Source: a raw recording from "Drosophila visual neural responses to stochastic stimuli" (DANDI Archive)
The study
The authors manipulate ion channel expression in single neuron types of the fruit fly motion-detection circuit, and ask how the timing of excitatory and inhibitory inputs relates to the speed tuning of direction-selective T4 and T5 cells. T4 receives excitation from Mi1 and Tm3 and inhibition from Mi4 and CT1.

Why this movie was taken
It is one of many recordings of neurons in this circuit, made in control and manipulated flies during visual stimulation; it was not chosen for what it shows and may be uneventful. This is a living female Drosophila with RNAi against a nicotinic acetylcholine receptor in Mi1. Two-photon imaging (930 nm) of the optic lobe; Mi1 neurons carry GCaMP6f (grey, brighter when calcium rises). One panel. The clip lasts 59.69 s (195 frames, each the average of 4 raw frames, about 0.31 s apart), from raw frames 8689-9468 of 11576. Times assume 13 Hz; the series header says 3 Hz, taken to be an error. What was shown during the clip is not stored. Averaging hides fast changes. Frames appear already motion-corrected, so black margins and jumps can occur; bleaching is not corrected. Contrast is fixed within this movie only. Horizontal stripes or uniform flicker are probably stray stimulus light. Scale unknown; the picture may be rotated or mirrored.

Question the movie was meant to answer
Does calcium in Mi1 neurons with this receptor knocked down change over time during the visual stimulus session, and if so where and how fast?

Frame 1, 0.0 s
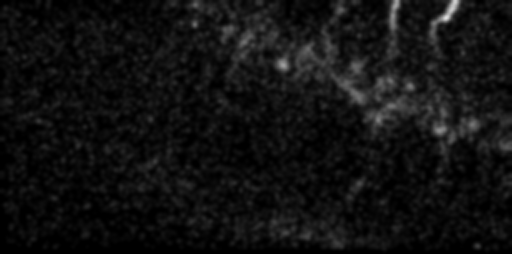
Mi1 is a columnar interneuron of the fly medulla, repeated roughly once per visual column. In other work, L1 releases glutamate, which inhibits Mi1 through a chloride channel, so light, by quieting L1, depolarizes Mi1 and raises its calcium. This ON selectivity is shared with GABAergic inhibition, and removing the glutamate channel from single cell types does not abolish the responses (PMC6845231). Mi1 also receives cholinergic input from L3 and L5, has its dendrites in layers M1 and M5, and is itself a cholinergic input to T4 dendrites in M10 (PMC7655108). Here RNAi targets one nicotinic receptor in Mi1, which should weaken that cholinergic drive; the question is whether and how fast GCaMP6f still reports calcium changes during stimulation.

At this moment the Mi1 arbors form a patchy, slanting band of varicosities, as expected where neighbouring columns branch in a shared medulla layer. Thin neurites run into it from one side, probably axons or cell-body fibres, and two of them are much brighter than the rest, while a faint second zone near the opposite edge may be another arbor layer. Which layer is which cannot be settled from this view. Most terminals are dim, consistent with low calcium or sparse indicator in the plane, and a few varicosities stand out. Because brightness also depends on indicator amount and focus, one frame cannot show which are active; only change over time can.

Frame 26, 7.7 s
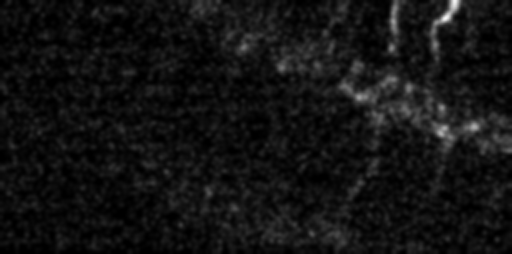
Mi1 calcium probably fell and recovered over these seconds, with different timing in different columns. The arbors beneath the two bright neurites were dimmest at about 1.5 s and stayed low until 3.4 s. The kinked neurite recovered first, by 3.7 to 4.0 s, with nearby arbor. An isolated bouton toward the band's near end brightened at 4.6 s, the axons and the opposite zone peaked at 5.8 s, and the straighter neurite peaked only at about 6.5 s with the hooked varicosity below it. By 7.7 s these columns had eased a little, while the patches farther along the band stayed dimmer than at the start.

Such staggering would fit each Mi1 following contrast at its own point in visual space, with L1 disinhibition still driving it despite the receptor knockdown. Stray light, probably from the stimulus display, was unsteady until about 3 s and steady afterwards, so the stimulus may have changed just before the recovery. No stimulus record is available, however, and the blurred detail at 1.5 s means a focus shift could explain part of the dip.

The thin processes running from the band toward the faint zone are clearer than at the start, supporting the idea that the two are arbor layers of the same columnar cells.

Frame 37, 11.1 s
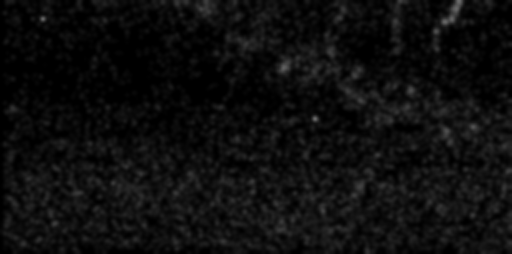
Mi1 calcium probably fell again, in one quick step followed by a slow decline. The columns around the two bright neurites lost more than a third of their signal between 7.4 and 8.0 s, then sank gradually to about a third of their earlier level by 11.1 s, when the varicosities were barely visible. A cluster at that end of the band briefly brightened at 8.3 s, and the isolated bouton held out longest, dropping mainly between 9.5 and 9.8 s. The processes toward the faint zone faded too, and the straighter neurite lost slightly more than its kinked neighbour. Farther along the band, the middle patch held its signal through 10.8 s, and the bouton at its edge brightened slightly and still persists.

GCaMP6f usually decays within a few hundred milliseconds, so indicator kinetics could produce the first step but would not stretch the rest over three seconds; Mi1 calcium may be tracking a slow loss of drive, perhaps renewed L1 inhibition as local light dims. Stray light also turned unsteady again at about 8.3 s, so a change of stimulus may accompany the decline. The uneven fading argues against simple bleaching, and the second dip suggests recurring modulation, but a tilted focus shift remains possible.

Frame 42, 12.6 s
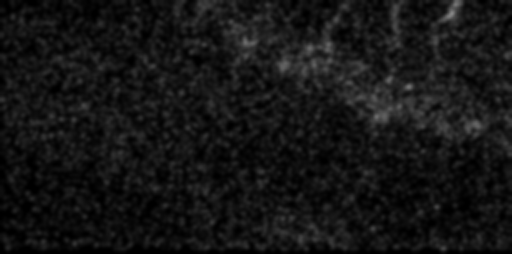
Mi1 calcium probably began to rise again, in one modest step. The decline continued past 11.1 s: the arbor band was faintest at about 11.4 to 11.7 s, and by 11.7 s the straighter neurite had almost vanished. By 12.0 s, one averaged frame later, varicosities had brightened along much of the band, the kinked neurite had partly recovered, and a thin third neurite showed beside the middle patch. The band has stayed brighter through 12.6 s without climbing further, and the faint zone near the opposite edge is weakly visible again.

A rise within about 0.3 s suits GCaMP6f's fast onset and would fit renewed L1 disinhibition across many columns. Such near-synchrony contrasts with the staggered recovery earlier. It also fits tissue returning to focus, since neurites and arbors came back together, and background light rose at 12.0 s, which inflates the band's brightening. The neurites' recovery against that background is the stronger evidence for a real change in their signal, but does not separate calcium from focus.

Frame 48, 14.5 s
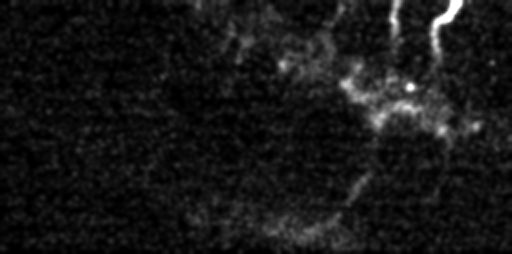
Calcium in a few neighbouring Mi1 columns has probably climbed to its highest level so far. The kinked neurite brightened sharply at 12.9 s, it and the arbors beneath slipped back at 13.2 s, and both then climbed unevenly to 14.5 s. The varicosities under the two neurites gained most, above all a small bouton between the two neurites, while the patches farther along the band gained less. From the low at 11.7 s the main recovery took nearly three seconds.

A process now runs from these varicosities into the opposite zone, which brightened too, strengthening the case for one axon linking two arbor layers. Because neurite, arbors and axon rise together, a graded depolarization spreading through the cells is plausible, perhaps from local light reducing L1 inhibition. Stray light steadied at about 13.2 s, as it had just before the recovery at 3.7 s, so the same phase of a stimulus could be driving both. The sharper detail means tissue returning to focus, tilted toward these columns, could account for much of it.

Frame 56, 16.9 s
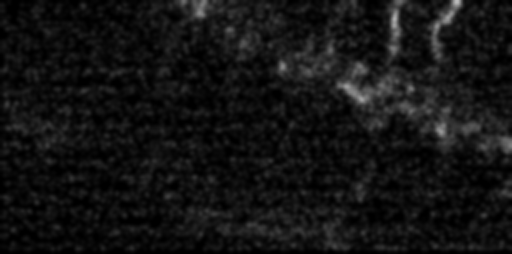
Mi1 signal around the two bright neurites stayed high for about two seconds and then fell, but the way its pattern changed favours a shifting focal plane over calcium alone. After a dip at 14.8 s, the band recovered through 15.4 to 16.0 s with its emphasis moved: the small bouton between the two neurites and the arched varicosities never regained their 14.5 s level, while the straighter neurite, the hooked varicosity and the middle patch all peaked around 15.7 to 16.0 s. By 16.0 s, arbor appeared at the band's near end where little had been visible, and it persisted as most of the band and the axon toward the opposite zone faded by 16.9 s. The kinked neurite lost most after 15.7 s; its neighbour outlasted it.

Calcium could rise in some columns as it falls in others if light moves across their receptive fields, and the shared peak of the straighter neurite and the hooked varicosity would fit one cell's response. But new structures emerging while others lose their outline suggest a tilted plane sliding through the tissue, which weakens the earlier suggestion of a graded depolarization spreading through the cells.

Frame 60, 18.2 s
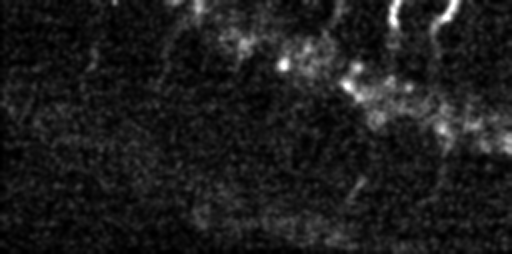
Mi1 signal recovered along most of the arbor band, probably through a mix of rising calcium and tissue returning to focus. The band stayed weak at 17.2 s, then both neurites and several boutons beside the middle patches brightened by 17.5 s, within one averaged frame. Recovery was uneven: by 17.8 s the neurites and the hooked varicosity had slipped back, while a compact bouton at the edge of the middle patch kept climbing and the arbor beside it filled in. By 18.2 s most varicosities were bright again.

Boutons of different columns diverging at 17.8 s would fit local calcium signals driven by contrast at different points in visual space. Yet the straighter neurite argues for movement: its outer stretch is brightest at 18.2 s while the stretch nearest the arbors has faded, which calcium spreading through a continuous process would not readily produce. The kinked neurite, by contrast, was brightest at 17.5 s. Fine processes emerging on both sides of the band also suggest refocusing, and stray light rose at 18.2 s, so the gain cannot be read as calcium alone.

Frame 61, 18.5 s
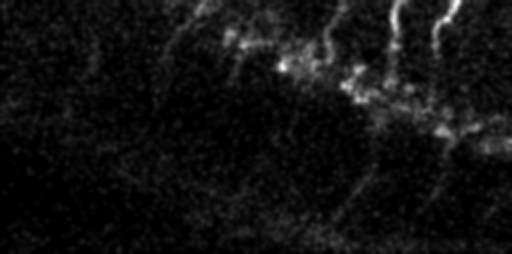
Mi1 calcium shows no clear overall rise in this one averaged frame; instead, the cells probably came into a different or sharper focal plane. The two bright neurites regained the stretches nearest the arbors that were faint at 18.2 s, and the third neurite can now be followed into the middle patch. On the other side of the band, two thin axons extend farther toward the faint zone. Meanwhile several boutons dimmed, the hooked varicosity by about a quarter. The diffuse glow around the varicosities thinned too, partly because stray light fell by half, leaving separate boutons joined by fine branches.

A calcium rise would be expected to brighten boutons along with their parent neurites, so this mixed change supports the movement reading from 18.2 s, although local calcium falls in some boutons remain possible.

The view gives the clearest evidence yet of Mi1's columnar plan: a neurite enters, branches in one layer, and probably continues as an axon toward a second. Whether these are M1, M5 or M9/M10 is still unresolved.

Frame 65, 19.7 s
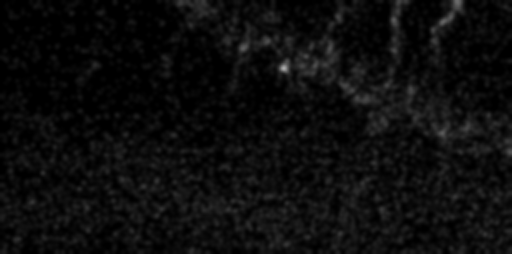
Mi1 signal around the two bright neurites fell in two steps as stray light became unsteady again, and the first step is the larger. By 18.8 s, one averaged frame later, the straighter neurite and kinked neurite had lost nearly half their signal, the hooked varicosity and isolated bouton about 60 percent, and the axons had dimmed, even though background light rose. At 19.1 s the compact bouton at the edge of the middle patch and the outer kinked neurite rebounded, but the hooked varicosity recovered little. The neurites and edge bouton then dropped again between 19.1 and 19.7 s, and the axons can no longer be followed.

Each drop is quick enough for GCaMP6f decay after excitation stops, perhaps through renewed L1 inhibition. The edge bouton's rebound with little change in the hooked varicosity would fit column-specific drive. However, at 19.1 and 19.4 s the straighter neurite broke off short of the arbors, a sign of moving focus. By 19.7 s it could again be faintly traced to them, yet its outer stretch was dimmer, which loss of focus alone explains less easily. Background light also fell in that last step, but it does not account for the neurites' loss.

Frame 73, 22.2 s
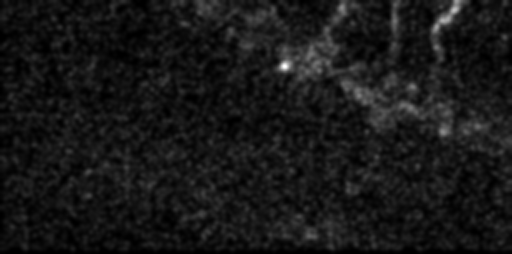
The column of the third neurite is now the best local candidate for a calcium rise in Mi1. The bouton at the edge of the middle patch brightened at 20.0 to 20.3 s with much of the band, was dim by 20.6 s, then climbed over about 1.3 s to its highest level of this interval at 21.8 to 22.2 s. The arbor beside it gained in the same proportion, roughly two thirds to three quarters, and the third neurite brightened with them. Background light was unsteady but already raised at 20.9 s, so stray light does not explain the climb. Contrast in that column's receptive field could raise calcium through the whole cell, but the bouton also became more compact, as refocusing would make it.

The plane did shift: the straighter neurite reached the arbors at 20.6 s but has since stopped short of them, while the kinked neurite, brightest around 21.2 s, stayed strong. The varicosities beneath these neurites blurred from 20.9 s and partly recovered by 22.2 s, when a faint spot reappeared in the opposite zone. With no clear common time course, a single calcium wave across columns is unlikely.

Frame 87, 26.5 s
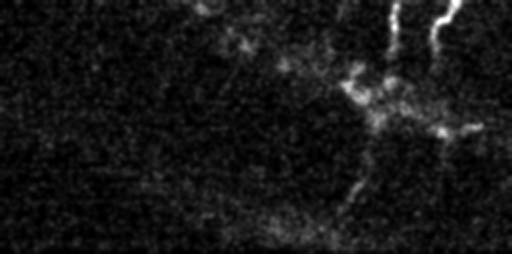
Calcium in the Mi1 columns around the two bright neurites probably rose late in this interval, in two stages. First, at 22.5 s, one averaged frame brightened both bright neurites, the hooked varicosity and the third neurite's column together, and the edge bouton reached its highest level so far. It faded unevenly, and by 23.7 s the edge bouton, third neurite and middle patch were all dim, after which they recovered only weakly.

Stray light steadied at about 23.5 s. Between 24.9 and 25.2 s the straighter neurite, the hooked varicosity, the axon beneath and the opposite zone then brightened sharply within one averaged frame, without any change in background light. They dipped at 25.8 s, when the image was softer, and were back by 26.2 s. The kinked neurite, the isolated bouton and its side branch followed later, between 25.8 and 26.5 s.

The hooked varicosity was already outlined at 24.9 s, so real depolarization, perhaps through L1 disinhibition, is a good candidate for the first of these steps, and the later rise of the kinked neurite's group would fit a neighbouring column responding after it. The softer frame and the third neurite's failure to return fit a tilted plane contributing to both.

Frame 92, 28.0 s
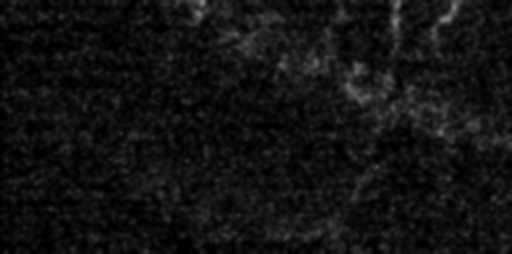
Mi1 signal in the columns around the two bright neurites peaked and then collapsed, having stayed raised for about two seconds since 25.2 s. The hooked varicosity and opposite zone were brightest at 26.8 s, although the kinked neurite had already dimmed. Axon and opposite zone had faded by 27.4 s, while the isolated bouton and its side branch stayed bright. Most of the remaining loss came between 27.4 and 28.0 s, leaving the bouton barely visible, whereas the middle patches changed little.

A fall this quick and this local would fit GCaMP6f decay after drive ends, perhaps as L1 inhibition returns in those columns. But the arbors blurred at 27.7 s, and the axon, nearly lost then, is faintly traceable again now that everything else is dimmer, so plane movement probably contributed.

At 27.4 s the straighter neurite could be followed through a curved branch into the hooked varicosity, suggesting that both belong to one Mi1 cell, probably with the axon that emerges just beyond.

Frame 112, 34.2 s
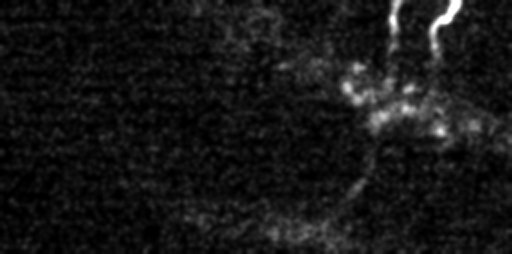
Calcium in the Mi1 columns around the two bright neurites probably rose strongly at the end of this interval, after about five seconds at a low level. The kinked neurite brightened for a moment at 32.0 s while the straighter one stayed faint, and the isolated bouton stood out at 31.7 to 32.0 s above a short process that may be an axon; all had dimmed again by 32.6 s. A first step came at 33.5 s, and between 33.8 and 34.2 s both neurites, the hooked and arched varicosities, the axon and the opposite zone brightened together to about twice their level, while background light changed little. The arch was already outlined, which favours real depolarization, perhaps through L1 disinhibition.

The middle patches did the opposite: their edge bouton faded between 33.5 and 34.2 s, and the third neurite had almost vanished. Different columns could see opposite contrast, but the lost neurite again suggests a tilted plane. These columns also rose at about 3.7, 12.9 to 14.5 and 25.2 s, roughly every ten seconds, each time close to when stray light steadied. Either the same phase of a repeated stimulus drives them, or it moves the tissue to one position.

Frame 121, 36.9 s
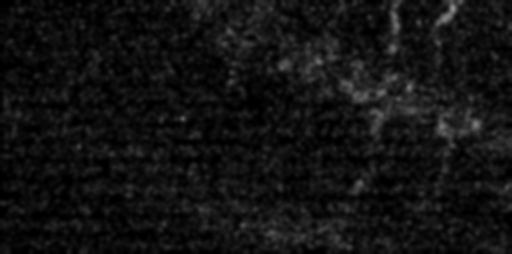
Mi1 calcium around the two bright neurites probably stayed raised for about 2.4 s, then fell. Neurites, hooked varicosity, axon and opposite zone remained bright through 35.7 s, and the isolated bouton brightened further by 35.1 s and again at 35.7 s. GCaMP6f decays too fast to hold a single brief transient that long, so any calcium signal here would need sustained drive, such as prolonged relief from L1 inhibition. Signal dipped at 36.0 s, returned largely at 36.3 s, and had collapsed by 36.9 s, with the kinked neurite and isolated bouton losing about two thirds while the middle patches changed much less.

The second axon, beneath the isolated bouton, became traceable again by 35.1 s and ran toward the opposite zone, as it had in earlier bright spells. It probably belongs to a neighbouring Mi1 column, perhaps the kinked neurite's cell. Its trace survives at 36.9 s although the bouton above has faded, and the straighter neurite again stops short of the arbors. Stray light was still steady at 36.9 s, so plane movement is a strong alternative to a return of L1 inhibition for this collapse.

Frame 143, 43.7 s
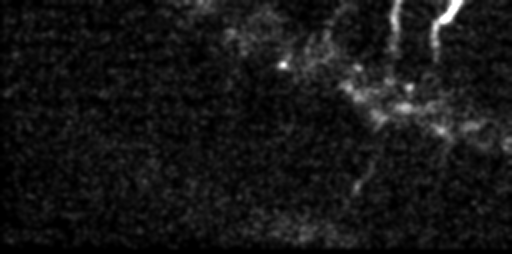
Calcium in the Mi1 columns around the two bright neurites probably stayed partly raised until about 38.5 s, fell, and rose again sharply by 43.7 s. The collapse at 36.9 s had reversed one averaged frame later. The isolated bouton then far outshone its neighbours from 37.2 to 38.5 s, peaking at 38.2 s, and nearly vanished by 39.1 s as arbors and neurites dimmed together and stray light turned unsteady. A fall shared across the field suits drive ending, but focus cannot be excluded.

These arbors then stayed weak for about four seconds, blurring at 41.5 s, while the middle patch's edge bouton recovered and the third neurite became traceable into its patch. Between 43.1 and 43.7 s, as stray light steadied, both bright neurites, especially the kinked one, roughly quadrupled, with strong gains in the hooked varicosity, several boutons and the axon; background light rose only modestly. Renewed L1 disinhibition could drive this, yet the boutons also sharpened, so refocusing may share in it.

The edge bouton was bright this time, so the opposition between columns suggested at 34.2 s is not consistent. The rises now recur about every ten seconds with the stray light's alternation, so a repeated stimulus, or movement tied to it, is more likely than spontaneous change.

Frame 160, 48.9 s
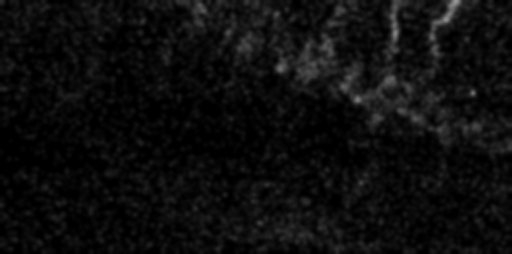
Mi1 signal around the two bright neurites lost nearly half of its peak within the first second, then held an intermediate level until its last drop at 48.9 s. By 44.6 s both neurites, the hooked varicosity, the isolated bouton and the axon had faded together, which GCaMP6f decay after returning L1 inhibition could produce. The same arbors blurred, however, while a varicosity at the band's near end brightened, so plane movement remains a rival explanation.

From 45.8 to 48.6 s these columns stayed at roughly twice their level before the rise at 43.7 s. The straighter neurite and the hooked varicosity had recovered by 45.8 s, the middle patch's edge bouton by 46.2 to 46.8 s, and the axon and opposite zone were clear by 47.1 s. The third neurite was traceable into its patch from 45.5 to 48.0 s, so this plane held both column groups, weakening the idea that one always disappears as the other returns. Sustained, weaker drive would fit.

Stray light became unsteady at about 48.6 s. At 48.9 s, one averaged frame later, the straighter neurite, hooked varicosity and isolated bouton each lost about half their signal and the axon was nearly lost. A shared calcium fall would fit, and the drop in background light alone does not explain it.

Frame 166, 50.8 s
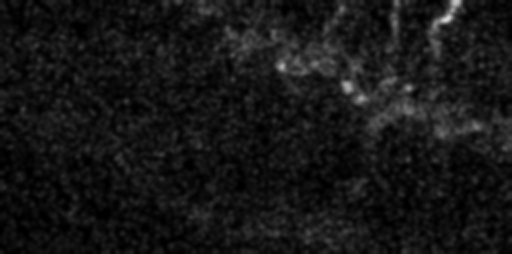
Mi1 calcium shows no sustained rise or fall over these two seconds, but two boutons of the hooked varicosity probably brightened locally at the end. They were modest and joined by a thin branch from 49.5 s, dimmed by 50.5 s, then became the arbor's brightest, most compact points by 50.8 s. Background light rose in that step too, but not enough to explain their gain. GCaMP6f can rise this fast, so a brief local input is plausible. However, the straighter neurite, which probably feeds this varicosity, did not brighten and the axon was lost, so a shift bringing the boutons into focus is at least as likely.

Earlier, the third neurite returned at 49.2 s as the straighter one dimmed, and ran into its patch through 50.2 s before fading. An axon could be followed from the arbors toward the opposite zone at 49.8 s, although the arbors were blurred. Structures thus keep trading visibility, as expected of plane movement, leaving no clear calcium wave across columns.

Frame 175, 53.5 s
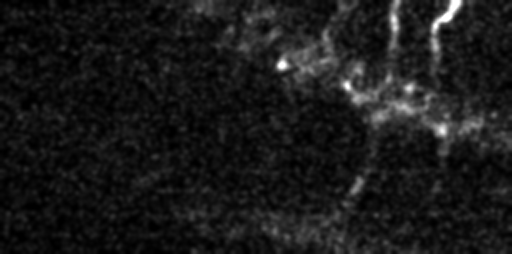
Mi1 calcium around the two bright neurites probably rose again, in a brief pulse and then a larger climb that also reached the middle patch's edge bouton. At 51.4 s both bright neurites, the hooked and arched varicosities and the isolated bouton brightened for a single averaged frame, and all had slipped back by 52.0 s. GCaMP6f could report a short input that way, though stray light was unsteady and a passing change of focus would look similar.

Signal then climbed unevenly from 52.3 s, with the largest step between 53.2 and 53.5 s, as stray light steadied. By 53.5 s both neurites, the hooked and arched varicosities, the small and isolated boutons, both axons and the opposite zone had brightened together, with no matching rise in background. The neurites and isolated bouton were already outlined at 52.9 s, which favours real depolarization, perhaps as L1 inhibition lifted across several columns. The gain in the edge bouton argues against a simple trade between column groups. Yet the arbors sharpened into separate branches, so refocusing probably contributed.

This rise comes about ten seconds after the one at 43.7 s and again as stray light settles, as expected if a repeated stimulus drives it or moves the tissue.

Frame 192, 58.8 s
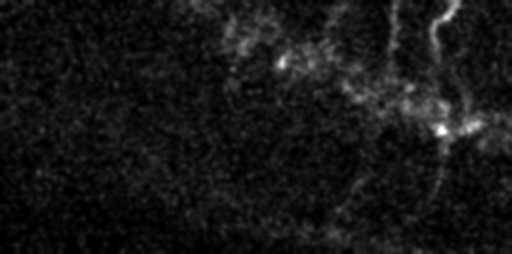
Mi1 signal around the two bright neurites reached its highest level and held it for about five seconds before dropping. Apart from a dip at 54.5 s, both neurites, the arched varicosities, the small bouton and the axon stayed bright from 53.5 to 58.5 s, and the hooked varicosity was brightest at 57.5 s. The isolated bouton and its side branch brightened further by 55.4 s, with the axon beneath traceable. A single brief GCaMP6f transient would have decayed within this time, so any calcium signal needs sustained drive, such as prolonged relief from L1 inhibition. Stray light was steady through most of this spell, as in the earlier bright ones, but this one was stronger and also lifted the middle and far patches.

Between 58.5 and 58.8 s, as stray light became unsteady, the neurites, hooked varicosity, small bouton and axon lost about 40 percent or more, while the isolated bouton and side branch lost only about a fifth. A fall that quick could be GCaMP6f decay as drive ends, with one column outlasting the rest. The arbors also blurred, however, and a thin process appeared leading to the side branch, so plane movement probably contributed.

From 56.0 to 58.5 s a thin process also left the far patch toward the opposite zone, probably another column's axon, which supports the repeated columnar plan.

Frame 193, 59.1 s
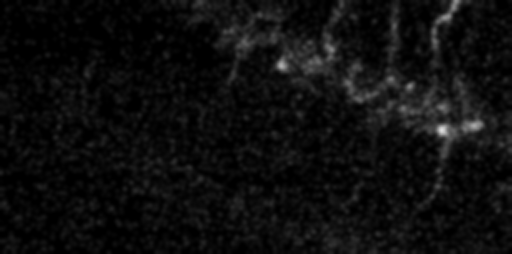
Mi1 signal fell further in this single averaged frame, by about a quarter to a third around the two bright neurites, even though the cells probably came into sharper or slightly different focus. The straighter and kinked neurites, the small bouton, and the isolated bouton with its side branch all dimmed, and the middle patch lost a little too. GCaMP6f decay after drive ended at about 58.5 s could continue this long. Background light also fell by about half, but the neurites and boutons lost signal beyond that change.

The third neurite held its signal and now runs into the middle patch, ending beside a newly distinct bouton, while the straighter neurite can again be followed through a curved branch into the hooked varicosity. That supports the link proposed at 27.4 s. The thin process from the far patch also returned, and the axon beneath the isolated bouton is traceable farther toward the opposite zone. Fine branches sharpening across several columns while diffuse glow thins, as at 18.5 s, points to plane movement in the same step, so the fall cannot be read as calcium alone.

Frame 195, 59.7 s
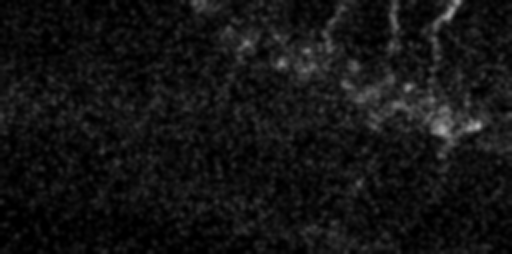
Mi1 signal dipped a little further across several columns and returned only in part, and a moving plane probably accounts for much of this small change. By 59.4 s the hooked varicosity had lost its outline, both bright neurites stopped short of the arbors and the axon beneath the isolated bouton had faded. By 59.7 s the kinked neurite reached the arbors again and the hook returned as separate boutons, but that axon was a short stub and the bouton ending the third neurite was gone. The small bouton between the bright neurites barely changed, which argues against a uniform loss of drive.

The isolated bouton became dimmer and broader while its side branch held more of its signal, so its prolonged rise may be easing, though blur could do the same. Raised background light makes the final recovery look larger.

Over the clip, Mi1 signal around the two bright neurites rose about every ten seconds, six times, in the stretches when stray light was steady, and sank when it was unsteady; single steps took about 0.3 to 2 s. A repeated stimulus, or tissue movement tied to it, is the likely organizer. Without a stimulus record or stable focus, neither calcium nor movement can be given the credit, and no effect of the knockdown can be established.

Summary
Mi1 cells repeat once per visual column. In other work, light quiets L1, relieving Mi1 of glutamatergic inhibition, with GABAergic inhibition also shaping the ON response (PMC6845231); Mi1 depolarizes and excites T4. Here, RNAi against one nicotinic receptor should weaken Mi1's cholinergic input.

The movie shows neurites entering a branching, bouton-rich layer and axons running toward a second arbor zone. Mi1 signal around the two bright neurites rose and fell about every ten seconds. It was raised at about 3.7 to 7.7, 13 to 18.5, 25.2 to 27.4, 34.2 to 36.6, 43.7 to 48.6 and 53.5 to 58.5 s, the last being strongest. It was lowest near 11.4 to 11.7 s. These spells coincide with stretches of steady stray light, each about five seconds long, which alternated with stretches of slow, unsteady stray light. The signal was about 1.7 to 1.9 times higher in the steady stretches, although mean stray light was nearly equal in both. The third neurite and the middle patch with its edge bouton showed almost no such difference.

Some rises may be real depolarization, because structures already outlined gained signal without added background light. But neurites, boutons and axons kept trading visibility, so a tilted, moving focal plane probably explains part of the change.

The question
The movie answers this only partly. Mi1 GCaMP6f signal clearly changes, in steps of about 0.3 to 2 s that build spells of roughly two to five seconds. The changes are strongest in the two bright neurites, the varicosities beneath them and their axons. Whether calcium changes is less certain. The best candidates are the rises at 24.9 to 25.2, 33.2 to 34.2, 43.1 to 43.7 and 53.2 to 53.5 s, and the sustained level to 58.5 s. The ten-second recurrence makes random drift an unlikely sole cause, but the stimulus could also make the fly move. Against calcium alone, the third neurite is faint at 26.5 s but clear at 59.7 s, when the axon is nearly lost, as plane movement would produce. Averaging hides anything faster than about 0.3 s. Two other flies with the same knockdown show a similar ten-second alternation of stray light, but one brightened only weakly in the steady stretches and the other did not. Two control recordings gave no clear alternation to compare. No effect of the knockdown can be judged.

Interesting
1. The columns around the two bright neurites brightened in all six stretches of steady stray light. Mi1 may respond to the changing stimulus, or the fly may move with it. The recurrence is fairly certain; its cause is not. Aligning the signal with the stimulus record, walking and measured axial motion would separate these.

2. The third neurite's column and middle patch did not follow that alternation, although they lie in the same arbor layer. Their receptive fields may see different contrast, or they may leave the plane when their neighbours enter it. Confidence is low. Volumetric imaging with a calcium-insensitive red marker and receptive-field mapping would test this.

3. The two bright neurites far outshone the third and most arbors, for example at 0.0 and 26.5 s. They may express more indicator, hold higher resting calcium or simply lie better in the plane. The difference is clear in this plane, but its meaning is uncertain. A co-expressed red reference, z-stacks and single-cell labelling would tell these apart and confirm which axon belongs to which neurite.

